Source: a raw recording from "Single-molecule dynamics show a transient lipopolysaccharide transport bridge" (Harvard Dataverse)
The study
The authors film single dye-labelled subunits of the lipopolysaccharide (LPS) transport machine (LptA, B, C, D or E) in bacteria, inferred to be live Escherichia coli. These proteins carry LPS from the inner to the outer membrane.

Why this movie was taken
It is one of several LptE recordings in a Figure 1 set covering each subunit. LptE is the outer-membrane lipoprotein. Cells are untreated and no stimulus is recorded. The file name contains "IPTG" and "JF", but the tag and exact dye are not stated. Yellow to white is labelled LptE, seen by TIRF, which lights only the cell side next to the coverslip. Blue is cell bodies from one inverted phase-contrast still, taken about 21 s earlier and repeated in every frame, so it cannot show change and may be offset. 150 frames, 0.10 s apart, 0 to 15.2 s, the start of a 51 s recording. Single panel, a spot-rich 30.7 µm square, 0.080 µm per pixel. Smoothed, static background subtracted, fixed contrast; bright objects saturate; no bleach or drift correction. Spots can vanish by bleaching, blinking or leaving the lit zone; some may be dye on the glass.

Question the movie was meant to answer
How do individual LptE molecules behave over time in untreated cells?

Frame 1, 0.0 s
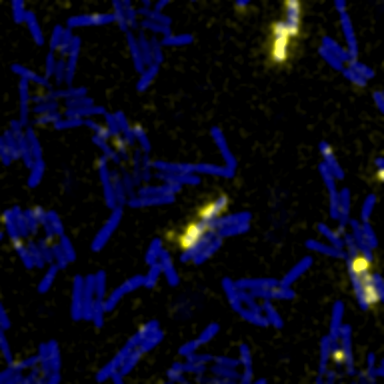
These are probably live *E. coli*, rods packed in small clusters, whose outer membrane has an outer leaflet built largely of LPS. From other work, LptB2FG with LptC extracts LPS from the inner membrane using ATP, LptA bridges the periplasm, and LptD–LptE inserts LPS at the surface. LptE, a lipoprotein anchored in the outer membrane's inner leaflet, sits as a plug inside the LptD β-barrel, helping it assemble and probably helping LPS pass. The recording asks whether single LptE molecules stay put, as expected for a plug in a barrel within a stiff, crowded membrane, or wander, as LptE not yet paired with LptD might.

At the start, labelled LptE is very unevenly shared. Most cells show no clear signal or one or two faint spots, sparse enough to be single molecules. A few cells carry dense signal along much of their length, too crowded to resolve individuals; they may express more LptE or have taken up more dye, perhaps because their envelope is damaged. One saturated focus in the cluster near the right edge probably holds many dyes, as an aggregate or debris, rather than one translocon. A single frame cannot yet separate anchored from mobile LptE, and spots beside cells may be dye on the glass.

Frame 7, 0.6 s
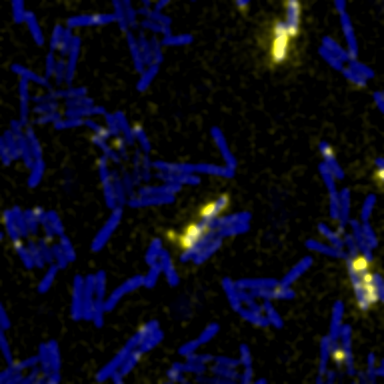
Most of the resolvable LptE spots hold their places on the cells over this first 0.6 s, including the faint pairs in the left-hand clusters and the spot at the tip of the upper-right chain. A molecule diffusing freely at about 0.1 µm²/s would typically have moved around 0.5 µm, so these are not roaming quickly. That fits LptE plugged into LptD in a crowded outer membrane, but slow drift, or dye stuck to the glass, would look the same over so short a time.

The clearest change is in the densely labelled cell near the right edge, where a compact focus stands out from about 0.2 s, roughly 1.3 µm from the saturated one, and brightens. Dyes recovering from blinking, or LptE entering the lit zone, could explain it; no spot is seen travelling there. A brief signal about 1 µm off the cells near the upper-right chain, lit at 0.1 s, fades within about 0.2 s, so it is probably loose dye, debris or a blinking dye on the glass. The dense cell at the top keeps its signal essentially unchanged, so bleaching is not yet evident there.

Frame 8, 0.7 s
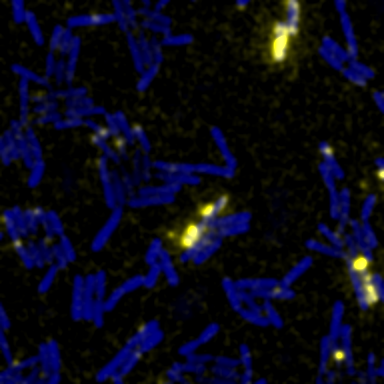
The compact LptE focus that appeared in the dense cell near the right edge has lost most of its contrast within one 0.1 s frame, leaving only a weak remnant, while the saturated focus about 1.3 µm away persists. An aggregate carrying many dyes would be expected to fade gradually, so this abrupt loss, after about 0.5 s in one place, suggests one or a few dyes blinking or bleaching on top of a crowded background. LptE moving away is less likely, because no matching spot turns up nearby, although the crowded signal could hide one. The loss therefore probably does not mean that an LPS translocon came apart.

On the rod lying alongside, small signals that stood out only in the previous frame, the clearest near its end, are also gone. They are too brief to tell a blinking dye from LptE passing through. A spot at the junction in the top dense cell weakens as well. The isolated spots on sparsely labelled cells, including the one at the tip of the upper-right chain, still hold position, which continues to fit LptE confined in the outer membrane.

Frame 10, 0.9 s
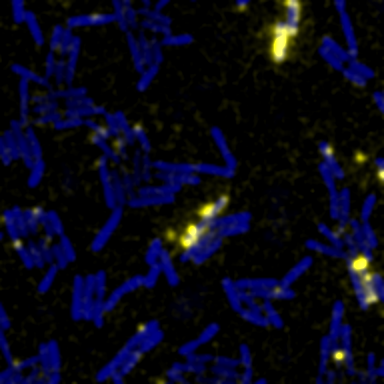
Individual LptE signals still mostly flicker in place rather than travel, as expected if dyes switch on and off on proteins held in the outer membrane. In the dense cell near the right edge, a modest compact spot stands out again by 0.9 s, about 1.3 µm from the saturated focus and where the earlier focus dropped out. Return to the same place supports the blinking explanation over LptE leaving, though a different molecule there could look the same. Farther along that cell, a bright patch holds through 0.8 s and then dims within one frame, leaving signal at the cell end; bleaching or blinking is likelier than coordinated movement.

Outside the cells, one weak spot fades while another, about 2 µm away, brightens. The fading one sits where an off-cell signal already flashed at 0.1 s, so it is better read as a dye at a fixed place on the glass going dark than as a particle that jumped to the second place. The second, lit only at 0.8–0.9 s, is probably loose labelled debris or a shed vesicle, not membrane-anchored LptE. The faint cell-associated spots, including the one at the upper-right chain's tip, stay put.

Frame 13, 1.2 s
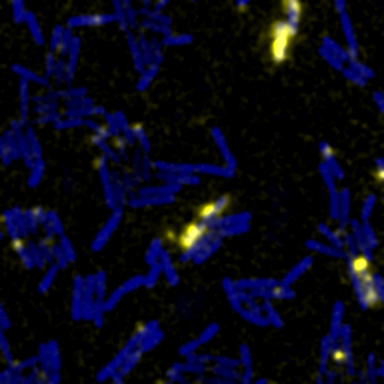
LptE on the sparsely labelled cells still shows no clear travel, and the longer watch tightens the limit on its motion. The spot near the tip of the upper-right chain has stayed within roughly 0.2 µm since the start; it weakens at 1.1 s and partly recovers in place, a change close to ordinary flicker. For a freely diffusing molecule, that would mean about 0.01 µm²/s or less. LptE held in LptD within the crowded outer membrane would behave this way, but so would LptE jiggling inside a small confined patch, or dye stuck to the glass.

The off-cell spot at 0.9 s contrasts with this: it is gone by 1.0 s and does not return. Such a brief visit suits loose labelled material leaving the lit zone, although bleaching is possible.

In the dense cell near the right edge, the returned compact spot weakens again from 1.1 s while the cell end stays labelled, consistent with further blinking or bleaching in a crowded LptE population.

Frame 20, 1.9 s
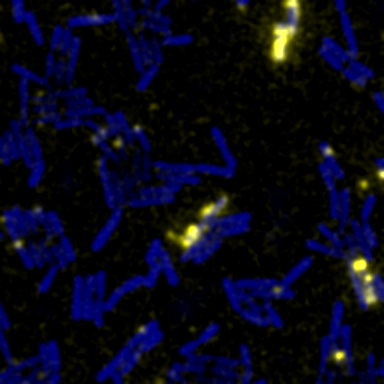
LptE on the cells remains essentially fixed. The spot near the tip of the upper-right chain is still within about 0.2 µm of its starting position, lowering the free-diffusion limit to roughly 0.005 µm²/s, consistent with LptE held in LptD in a crowded outer membrane.

An off-cell spot is a caution, though. About 1 µm from the nearest visible cell, the place that flashed at 0.1 and 0.7 s lights again at 1.4 s, stays put, vanishes at 1.8 s and returns at 1.9 s. It is probably dye or labelled debris stuck to the glass and blinking, unlike the brief visitor at 0.9 s. Immobility and blinking alone therefore cannot prove membrane anchoring.

In the dense cell near the right edge, the compact spot returns at 1.3 s about 1.3 µm from the saturated focus and persists. This second reappearance at nearly the same site strengthens the blinking explanation, although successive molecules at a confined site remain possible.

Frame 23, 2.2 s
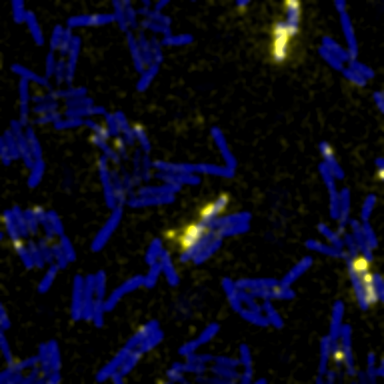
LptE on the sparsely labelled cells stays where it was: the spot near the tip of the upper-right chain and those in the left-hand clusters keep their places, as expected for lipoprotein plugged into LptD. Another 0.3 s adds little to the limit on their motion.

The off-cell spot weakens at 2.0 s, is bright again at 2.1 s and is gone at 2.2 s, without shifting. Going dark and recovering at one site further supports a blinking dye on the glass; whether this last loss is bleaching or another dark period is still open.

In the densely labelled cells, LptE signal changes locally without visible travel. The lower end of the top cell begins to dim from about 2.0 s and loses roughly a sixth of its signal by 2.2 s. That is rather quick for many dyes bleaching one by one, so shared dark states or a small change in how the cell meets the lit zone are also possible. One end of the central cell brightens slightly from about 2.1 s, perhaps as dyes recover. Beside the central cell, a compact spot present from the start brightens by about half at 2.0 s. It lies off the cell outlines, so it could be a shed vesicle or stuck debris rather than membrane-anchored LptE.

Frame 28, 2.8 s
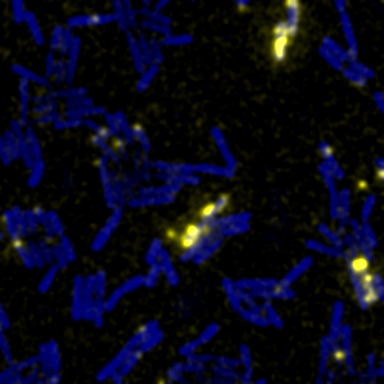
LptE on the sparsely labelled cells still does not travel. The spot near the tip of the upper-right chain remains within about 0.2 µm of its starting place after 2.8 s, so free diffusion there could be no faster than roughly 0.004 µm²/s. LptE plugged into LptD in the outer membrane would behave this way.

The main change is off the cells: a bright compact spot appears at 2.8 s about 1 µm from the nearest cell, apparently where the earlier one vanished at 2.2 s. If so, that loss was a dark period of about 0.6 s rather than bleaching, and the dye on the glass, or stuck debris, can still recover. A new particle landing there cannot be excluded.

In the dense cell near the right edge, the compact LptE spot stays bright through 2.6 s and then weakens in place, again probably through blinking or partial bleaching. The spot beside the central cell persists without moving, which suggests stuck material rather than a drifting vesicle.

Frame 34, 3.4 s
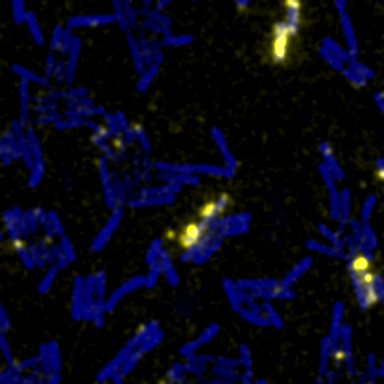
LptE on the sparsely labelled cells keeps its place while its brightness flickers, as expected if a plugged LptD-LptE complex is held in the outer membrane while its dye's output varies. The spot near the tip of the upper-right chain is weaker by 3.4 s but has not moved detectably, so dimming need not mean that LptE left its site.

In the dense cell near the right edge, the compact spot brightens at 2.9 s, drops at 3.0 s, then recovers and stays bright to 3.4 s, still about 1.3 µm from the saturated focus. Loss and return at one site within 0.2 s fit blinking better than LptE leaving and another molecule taking its place.

Off the cells, the spot seen at 2.8 s is gone by 2.9 s, with at most a trace at 3.4 s, so it was a one-frame burst, more like a blinking stuck dye than stable debris, though a brief landing remains possible. The spot beside the central cell also fades and recovers in place.

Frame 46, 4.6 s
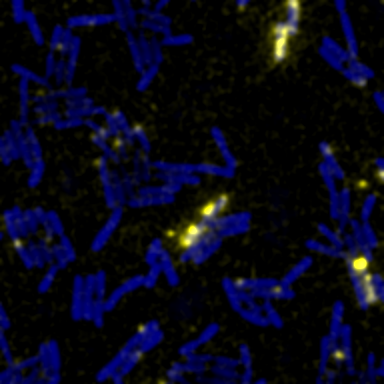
LptE on the sparsely labelled cells remains held in place. The spot near the upper-right chain's tip is still within about 0.2 µm of its starting position after 4.6 s, lowering the free-diffusion limit to roughly 0.002 µm²/s. LptE plugged into LptD in a crowded outer membrane fits this, though it does not prove that pairing.

In the densely labelled cells, LptE signal changes patch by patch without visible redistribution. The lower parts of the top and central cells are somewhat dimmer, while the central cell's upper focus holds its brightness. Bleaching could explain the dimmer patches, but dyes in a reversible dark state could too. The compact spot near the right edge weakens by 3.6 s to about half its contrast and stays there, in place.

The off-cell site lights at 3.8 s, dips at 4.0 s, relights faintly at 4.3 s and is bright again at 4.6 s, unmoved. These repeated returns make a blinking stuck dye likelier than the brief landing left open earlier. A faint new spot on a lower-central cell from about 4.3 s could be recovering LptE, and one at the upper edge of the left-hand cluster is fading toward background.

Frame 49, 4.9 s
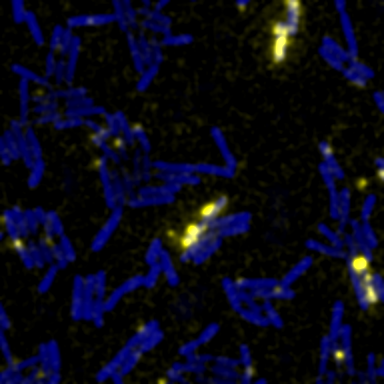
LptE on the sparsely labelled cells stays where it was over another 0.3 s. The spot near the tip of the upper-right chain and one at a gap between rods in the lower-right cluster keep their places, the latter sharpening slightly without shifting. This still fits LptE held with LptD in the outer membrane. The clearest loss is at the upper edge of the left-hand cluster, where a spot that had been fading reaches background by 4.9 s. No matching spot appears nearby, so a dye going dark is likelier than LptE travelling away. The faint spot on the lower-central cell weakens again, so it gives little evidence of LptE arriving.

The off-cell site drops at 4.7 s, is nearly dark at 4.8 s and returns at 4.9 s without moving, repeating the blinking expected of dye on the glass. In the dense cell near the right edge, LptE signal brightens at the far end at 4.9 s; dye recovery is the simplest explanation, though crowding hides individual molecules.

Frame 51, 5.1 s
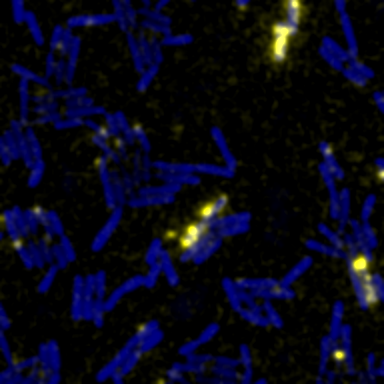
LptE signal on the cells changes in brightness rather than place, and one site now shows a clear recovery. The spot at the upper edge of the left-hand cluster, at background at 4.9 s, is lit again by 5.1 s within about 0.1 µm of where it faded. Loss and return at one site on a cell fit a blinking dye on LptE that stayed put, although replacement by another molecule would look the same.

In the cluster left of centre, one spot weakens from 5.0 s while another about 1.5 µm away strengthens by 5.1 s, which could look like a hop. Both were already visible at 4.9 s, though, and covering that distance in 0.2 s would need about 3 µm²/s, far too fast for a lipoprotein in the outer membrane, so two dyes flickering independently is likelier. The spots near the tip of the upper-right chain and in the lower-right cluster stay put.

In the dense cell near the right edge, the far end loses its compact peak by 5.0 s and dims further by 5.1 s, so its brightening at 4.9 s was brief. The off-cell site is faint at 5.0 s and dark by 5.1 s, another loss at the suspected glass-bound dye.

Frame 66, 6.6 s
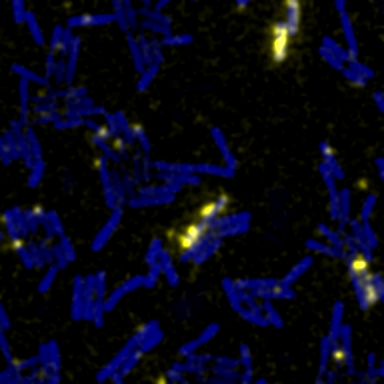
LptE on the sparsely labelled cells is still held in place. The spot near the tip of the upper-right chain flickers and is bright again by 6.6 s, within about 0.2 µm of its start, lowering the free-diffusion limit to roughly 0.0015 µm²/s. In the cluster left of centre, spots about 1.5 µm apart are clearly lit together at 6.6 s, supporting independent flickering dyes over the apparent hop considered at 5.1 s.

The largest loss is a bright spot on the cell at the right edge, strong at 5.3 s, weak by 5.6 s and gone by 5.9 s, probably through bleaching or a long dark period. The off-cell site about 1.7 µm away is lit again by 6.0 s and stays lit to 6.6 s. Because it had blinked at that same place since the start, its relighting is better read as the glass-bound dye than as that LptE arriving.

The saturated focus in the dense cell near the right edge shrinks abruptly at 5.1–5.3 s and stays smaller. Many dyes bleaching one by one would fade more gradually, so a shared dark state, or part of the aggregate leaving the lit zone, is at least as likely.

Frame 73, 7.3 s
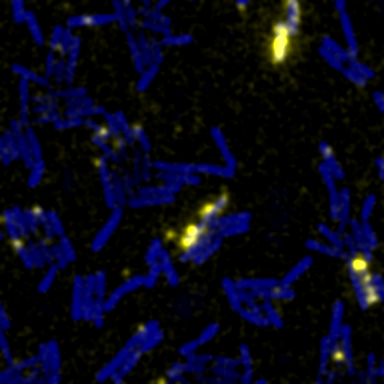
LptE on the sparsely labelled cells still keeps its place while single dyes change independently. The spot near the tip of the upper-right chain and the one in the lower-right cluster have not moved. In the cluster left of centre, one spot is weaker by 7.3 s while another has become brighter since about 6.6 s, as expected for separate dyes rather than a change in the whole cell.

The sharpest change is off the cells: the recurrent site, lit through 6.6 s, vanishes within one frame, with no track leading away. One-step loss at a place that has blinked repeatedly suggests one or a few dyes on the glass going dark again. A different faint off-cell spot appears by 7.2 s.

In the dense cell near the right edge, a weak compact spot is still visible about 1.3 µm from the saturated focus, slightly brighter at 6.9–7.2 s than just before. It lies at the site that weakened around 3.6 s but has not regained its earlier brightness. Part of the LptE signal there has therefore persisted, while the part lost at 3.6 s may have bleached or may still be dark.

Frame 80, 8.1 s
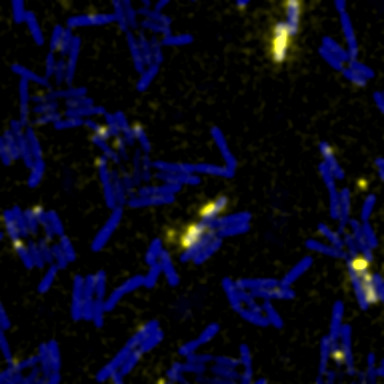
LptE on the sparsely labelled cells is still fixed while its dyes flicker. The spot in the lower-right cluster is bright through 7.8 s, then weaker from 7.9 s in the same place, and one on a cell near the upper left also dims by 7.9 s with no matching spot appearing nearby. Partial bleaching or blinking explains both better than LptE leaving its site. The spot near the tip of the upper-right chain has not moved.

The sharpest gain is off the cells: a compact spot, at most a trace at 7.9 s, is bright at 8.0 s and stays put to 8.1 s, about 1 µm from the nearest cell. It lies at the same place as the earlier off-cell flashes, so it is the recurrent site relighting, as expected of a blinking dye on the glass. The faint off-cell spot from about 7.2 s is gone by 7.4 s.

The saturated focus near the right edge regrows to nearly the size it had before 5.1 s. Its earlier shrinkage was therefore largely reversible, which bleaching is not. The dense central cell loses a little signal in its middle, while the top cell is essentially unchanged.

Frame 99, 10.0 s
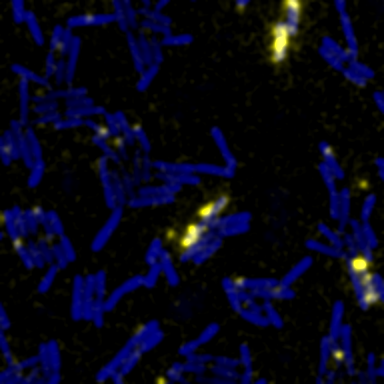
LptE on the sparsely labelled cells is still held in place. The spot near the tip of the upper-right chain has stayed within about 0.2 µm of its start for 10 s, lowering the free-diffusion limit to roughly 0.001 µm²/s. That fits LptE plugged into LptD in the crowded outer membrane, though a stuck dye would still look the same.

A spot brightens on a cell in the lower-right-of-centre cluster from about 9.2 s and flickers in place to 10.0 s. It lies at the same place as the faint spot seen there at 4.3–5.0 s. A neighbour about 3 µm away stays lit and no spot travels between them, so a dark dye recovering on resident LptE is likelier than arrival by diffusion. In the cluster left of centre, the lowest spot lasts through 9.7 s and is gone by 10.0 s, through bleaching or another dark period.

The off-cell site lit from 8.0 s fades to a trace by 9.0 s, then returns unmoved by 9.1 s and flickers to 10.0 s. That weakens the landing-particle explanation and favours blinking dye on the glass.

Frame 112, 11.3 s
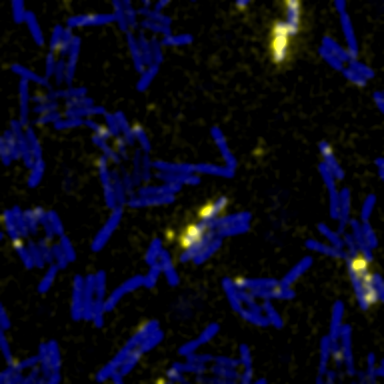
The spot at a gap between rods in the lower-right cluster loses more than half of its signal without leaving its place. It is bright through 10.4 s, weaker at 10.6 s and steady at a lower level from about 10.9 s, with no new spot nearby to suggest travel. A fall to a stable lower level suggests that one or more of several dyes there bleached or went dark, and that the spot was not a single fluorophore. LptE near the tip of the upper-right chain stays lit and unmoved, so the dyes change independently while the protein probably remains held in the outer membrane.

In the cluster left of centre, the lowest spot, dark since about 10.0 s, returns by 11.0 s at the same place. Its loss was therefore a dark period of roughly 1 s rather than bleaching, although it lies at the outer edge of a rod and may not be membrane-bound.

In the dense cell near the right edge, the compact spot still marks a persistent site about 1.3 µm from the saturated focus. The off-cell site is dark by 10.2 s, consistent with its earlier blinking. A faint signal elsewhere off the cells at 11.3 s is too brief to interpret.

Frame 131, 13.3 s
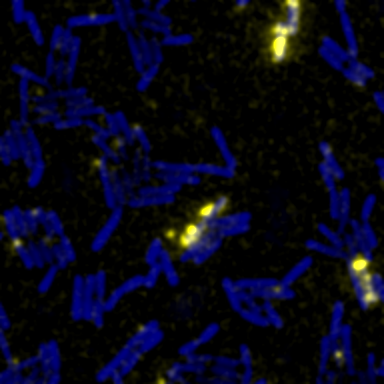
The spot in the lower-right cluster remains in place at the reduced level reached by 10.9 s, with only frame-to-frame flicker to 13.3 s. The part of its signal lost around 10.6 s has not come back, so bleaching of some of its dyes is now more likely than a short dark period.

Elsewhere, single LptE sites go dark without visible travel. The spot in the lower-right-of-centre cluster that had brightened from about 9.2 s is gone by 11.9 s while its neighbour stays lit. The upper-left spot in the cluster left of centre is lost within one frame at about 12.9 s. Such abrupt losses suit one or a few dyes going dark together. LptE near the tip of the upper-right chain stays in place through 13.0 s, then dims by 13.3 s. With no matching spots nearby, bleaching or blinking is likelier than release from LptD.

Off the cells, a spot about 1 µm from the nearest cell is bright at 11.6 s, nearly dark at 11.9 s, relit at 12.2 s and gone by 13.0 s, at the familiar glass-bound site.

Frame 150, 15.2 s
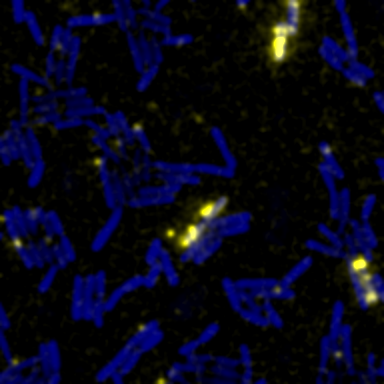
LptE near the tip of the upper-right chain recovers in place: its spot, weak at 13.3 s, is bright again by 13.6 s, then dims somewhat by 15.2 s. That brief dimming was therefore reversible, so neither permanent bleaching of its whole signal nor release from LptD is needed to explain it. Over 15 s the spot scatters by only about 0.05 µm, and this scatter does not grow between 0.1 and 10 s. Steady free diffusion would have to be slower than roughly 0.0001 µm²/s, though rapid jiggling inside a small domain would average out within each exposure.

In the dense cell near the right edge, LptE signal at the far end rises from about 13.5 s, peaks near 13.8 s and stays high, probably as dyes recover, while the lower focus of the central cell dims over the last 1.5 s. A faint spot also emerges on a cell of the upper-centre cluster by 14.6 s and stays put, probably a dye recovering on resident LptE. The familiar off-cell site flashes at 13.4 s, lights again at 14.3 s and is gone by 15.2 s.

Overall, resolvable LptE flickers but does not visibly roam, consistent with anchoring alongside LptD, though immobility alone cannot prove that pairing or show LPS transport.

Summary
LPS leaves the inner membrane through LptB2FG-C, crosses the periplasm on LptA and reaches the surface through LptD-LptE. From other work, LptE plugs the LptD barrel [PMC3944529]. Here, resolvable labelled LptE flickered but did not visibly roam. The spot near the tip of the upper-right chain stayed in place from 0 to 15.2 s, with a scatter of about 0.05 µm that did not grow with time; it dimmed briefly at 13.3 s and recovered by 13.6 s. A spot at the upper edge of the left-hand cluster reached background at 4.9 s and was relit in place by 5.1 s, which fits a blinking dye better than protein leaving. Other losses lasted to the end: the spot on the cell at the right edge by 5.9 s, the upper-left spot in the cluster left of centre at about 12.9 s, and over half of the lower-right cluster's spot by 10.9 s. That last spot lies close to a gap between rods and may be off-cell.

A few densely labelled cells kept signal throughout. The lower part of the top cell dimmed at about 2 s and was partly bright again by 15.2 s, and the saturated focus near the right edge shrank at 5.1–5.3 s and largely regrew by 8.1 s, so bleaching alone cannot explain these changes. One off-cell site blinked from 0.1 s to 15 s, for example lit at 1.9, 4.6 and 8.1 s, showing that stuck dye can mimic anchored LptE.

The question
The movie answers it partly. Individual LptE signals mostly stay put and flicker, with no convincing long-range movement; 0.0, 1.9, 4.6, 8.1 and 15.2 s show the upper-right spot in one place. If it diffused freely, its coefficient would be below roughly 0.0001 µm²/s. Fast motion inside a small domain, such as the 0.18 µm radius reported for the outer-membrane transporter FepA [PMC5147803], would average out at 0.1 s per frame and is not excluded. Such frames can show movement: in an untreated LptC recording of the same dataset, the signal pattern on cells rearranges within seconds, whereas here it is about 90% preserved after 5 s. Quickly moving molecules could still blur and be missed. One-molecule identity is unproven, crowding hides motion in dense cells, and the off-cell blinker shows that immobility is not specific to membrane LptE. Neither pairing with LptD nor LPS transport is shown.

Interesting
1. LptE in the central dense cell stays in separated patches from 0.0 to 15.2 s. They could be outer-membrane protein islands, known from other work [PMC5852019], or aggregates or uneven contact with the glass. The pattern is clear; its cause is uncertain. Test by co-imaging LptD or BamA with a uniform membrane label.

2. A few cells carry far more labelled LptE than their neighbours. Uneven expression, dye entering damaged envelopes or dead cells could explain this. The difference is clear; its cause is unknown. Test with a viability dye, an untagged strain given the same dye, and an inducer titration.

3. Some isolated spots lie at or near cell ends, including the tip of the upper-right chain and the upper edge of the left-hand cluster. LptE might be retained at old poles, toward which growing *E. coli* segregates old outer-membrane proteins [PMC9242858]. Confidence is low: the spots are few and the cell image may be offset. Test by mapping many molecules against pole age, with simultaneous outlines and a random-position control.

